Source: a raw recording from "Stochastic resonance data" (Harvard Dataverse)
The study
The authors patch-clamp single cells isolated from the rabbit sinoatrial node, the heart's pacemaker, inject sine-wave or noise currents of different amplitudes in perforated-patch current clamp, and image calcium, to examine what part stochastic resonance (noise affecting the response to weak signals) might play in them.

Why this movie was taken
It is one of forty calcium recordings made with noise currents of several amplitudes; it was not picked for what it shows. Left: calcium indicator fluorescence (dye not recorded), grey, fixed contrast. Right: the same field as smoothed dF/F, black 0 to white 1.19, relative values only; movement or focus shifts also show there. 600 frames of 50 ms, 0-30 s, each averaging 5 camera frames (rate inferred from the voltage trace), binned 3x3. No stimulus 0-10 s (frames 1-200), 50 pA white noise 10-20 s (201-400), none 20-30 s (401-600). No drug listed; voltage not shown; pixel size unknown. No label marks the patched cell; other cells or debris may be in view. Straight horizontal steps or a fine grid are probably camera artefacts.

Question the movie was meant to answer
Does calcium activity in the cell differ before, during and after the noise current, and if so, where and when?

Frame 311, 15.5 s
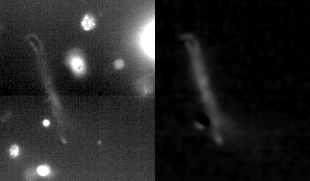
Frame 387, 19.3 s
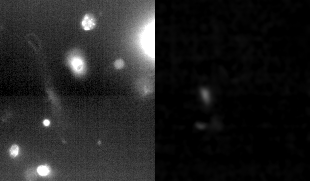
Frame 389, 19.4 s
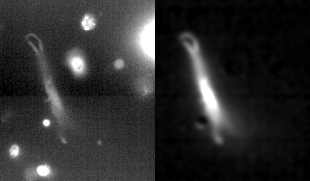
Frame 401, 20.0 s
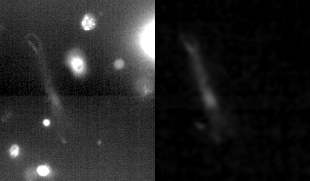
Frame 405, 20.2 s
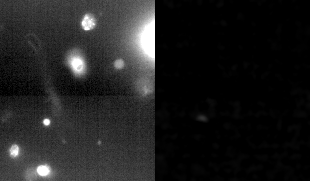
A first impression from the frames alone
The foot of a full beat and the later failed release occupy nearly the same compartment. Seen: at 12.8 s, the start of about the fifth beat, the thick middle is bright while the upper arm and both ends stay dark. After the noise, at 20.5 s and especially 21.4 s, the signal fills nearly the same stretch and fades steeply near the same junction with the upper arm. The arm is visible in full beats, so poor detection alone does not explain its darkness. Inference: one regional release unit may either lead a whole-cell beat (noise on) or fail (noise off), with membrane excitability deciding the outcome. The edge could mark a change in ryanodine receptor density, store content or cell thickness. The camera seam lies slightly below this edge and does not coincide with it.

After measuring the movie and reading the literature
Same cell region starts beats and fails
In one heart pacemaker cell woken by electrical noise, the thick middle of the cell released calcium just before 15 of 17 whole-cell beats and kept releasing it for a few seconds after the noise, mostly without spreading, but the exact place and outline changed from event to event.

Two tests that the mechanism needs could not be run: voltage is not shown and the cell was not stained. A third came out against the first reader: outlines of led and failed releases are no more alike than random placement within the thick middle (overlap 0.48 against 0.47).

What is seen is still definite. The cell is silent for 10 s, beats during noise, then falls quiet. The middle leads 15 of 17 full beats by more than 10 ms, and no other segment leads any. After noise, six small events stay essentially in the middle; in the clearest, frame 428, the arm is below its 3.4% detection limit. The two frames the reader chose overlap by 0.84, but pairs in general range from 0 to 0.94. Compared with random placement along the whole cell, overlap is high (0.48 against 0.15). So the territory is shared; the outline is not. It nearly coincides with the brightest resting part, and geometry may define it.

The reader proposed that one release either leads or fails, with excitability deciding. Five of six failed events were only 5-15% of a full beat, while 14 of 15 led beats ignited with 15% or more. Only frame 428, at 31%, exceeds what preceded four led beats. A smaller trigger therefore suffices for most failures. The events at 19.9 s, still in noise, and 20.5 s spread weakly to the arm, so failure is graded.

Beats 1 and 2 have almost no lead; it grows to about 57 ms by beat 10 and then varies without trend. This holds at thresholds of 20-50% but could not be measured at 10%. At the 30% threshold, distant parts start within 10 ms of one another in 12 of 17 beats, suggesting a membrane signal; that is inference. Frames average 50 ms and may be filtered in time, so milliseconds are uncertain; averaging whole frames would not pick out the middle.

Two of five other movies (586, 597) show the same relation clearly, one partly (610), two not (591, 578). No wider claim is made.

The source paper reports larger local releases under noise; passages read give no location for led and failed events, and its figures and videos could not be seen. The nearest result, PMC8063038, already links failed ignition to failed escalation of local release, and PMC5612473 mentions preferred release locations. What is left is a new case: one broad territory that takes over as leader and holds the last failed releases. Next: repeat the lead at 100 frames per second against the deposited voltage, then stain the same cell for ryanodine receptors and SERCA.

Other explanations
1. Geometry: the thickest part has most store and dye. As pure detection, about 10% (arm limit 3.4%; normalised edges persist). As the cause of the territory it is not excluded: brightness and territory coincide. About 40%, compatible with the main explanation.
2. Structural compartment with a fixed border. Against: outlines no more alike than random placement within the middle, wide edges. About 10%; needs staining.
3. Frame timing and averaging. Each frame averages five camera frames (50 ms), the deposit may be filtered in time, and only about 300 frames may be distinct; noise correlation between neighbouring frames is 0.20, equal for odd and even pairs, so I found no plain frame duplication. Millisecond leads are interpolated and may be distorted, and foot edges are truncated. It cannot select the middle over the arm, since whole frames are averaged, nor make separate after-noise events.
4. Movement, focus, bleaching, seam, saturation: background SD about 1%, no saturation. Under 3%.
5. Noise current as direct cause of local release: releases continue to about 5 s after it ends. Under 5%.

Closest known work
Nearest: PMC8063038 (opened; guinea pig). Missed action-potential ignitions follow failed escalation of the local-release ensemble, and washout reverses the order. Same: local release grows with awakening, failed ignition goes with a smaller release. Differs: cAMP trigger, area not location.
PMC13174630 (opened, source): same preparation and protocol, larger local releases under noise; no map of led versus failed beats in passages read.
PMC5612473 (opened; guinea pig and rabbit): not every place makes local releases and some are preferred over several cycles; no failure comparison.
PMC3695077 (opened; rabbit): local releases before each beat, varying by cycle; firing cells.
PMC11592670 (opened; rabbit): large receptor clusters act as hubs; a possible basis.
Left as new: one cell in which the same broad territory leads 15 of 17 noise-era beats and holds the after-noise releases, with the lead growing over the first ten beats.

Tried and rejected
Fixed outline: rejected; overlap within the middle equals chance, 0.48 against 0.47. Same release with a different outcome: fails for 5 of 6 after-noise events. Origin shift unique to after-noise events: rejected, same as beats 3-7, p=0.88; my earlier comparison pooled the beats and counted frame 399, which is inside the noise period. Lead tied to preceding interval: rho -0.08, p 0.77. Lead growth over all beats: levels off, rho 0-0.24 for beats 10-17; the 10% threshold gave missing values and spreads to 131 ms. A check failed on a missing module. In a check event lists for 578 are contaminated at bin 0 and lead bins 55-59 in 597 are end noise; neither was counted, and the 586 plateau at frames 310-326 was not used for lead. Further searches without a led-versus-failed territory report: checks.

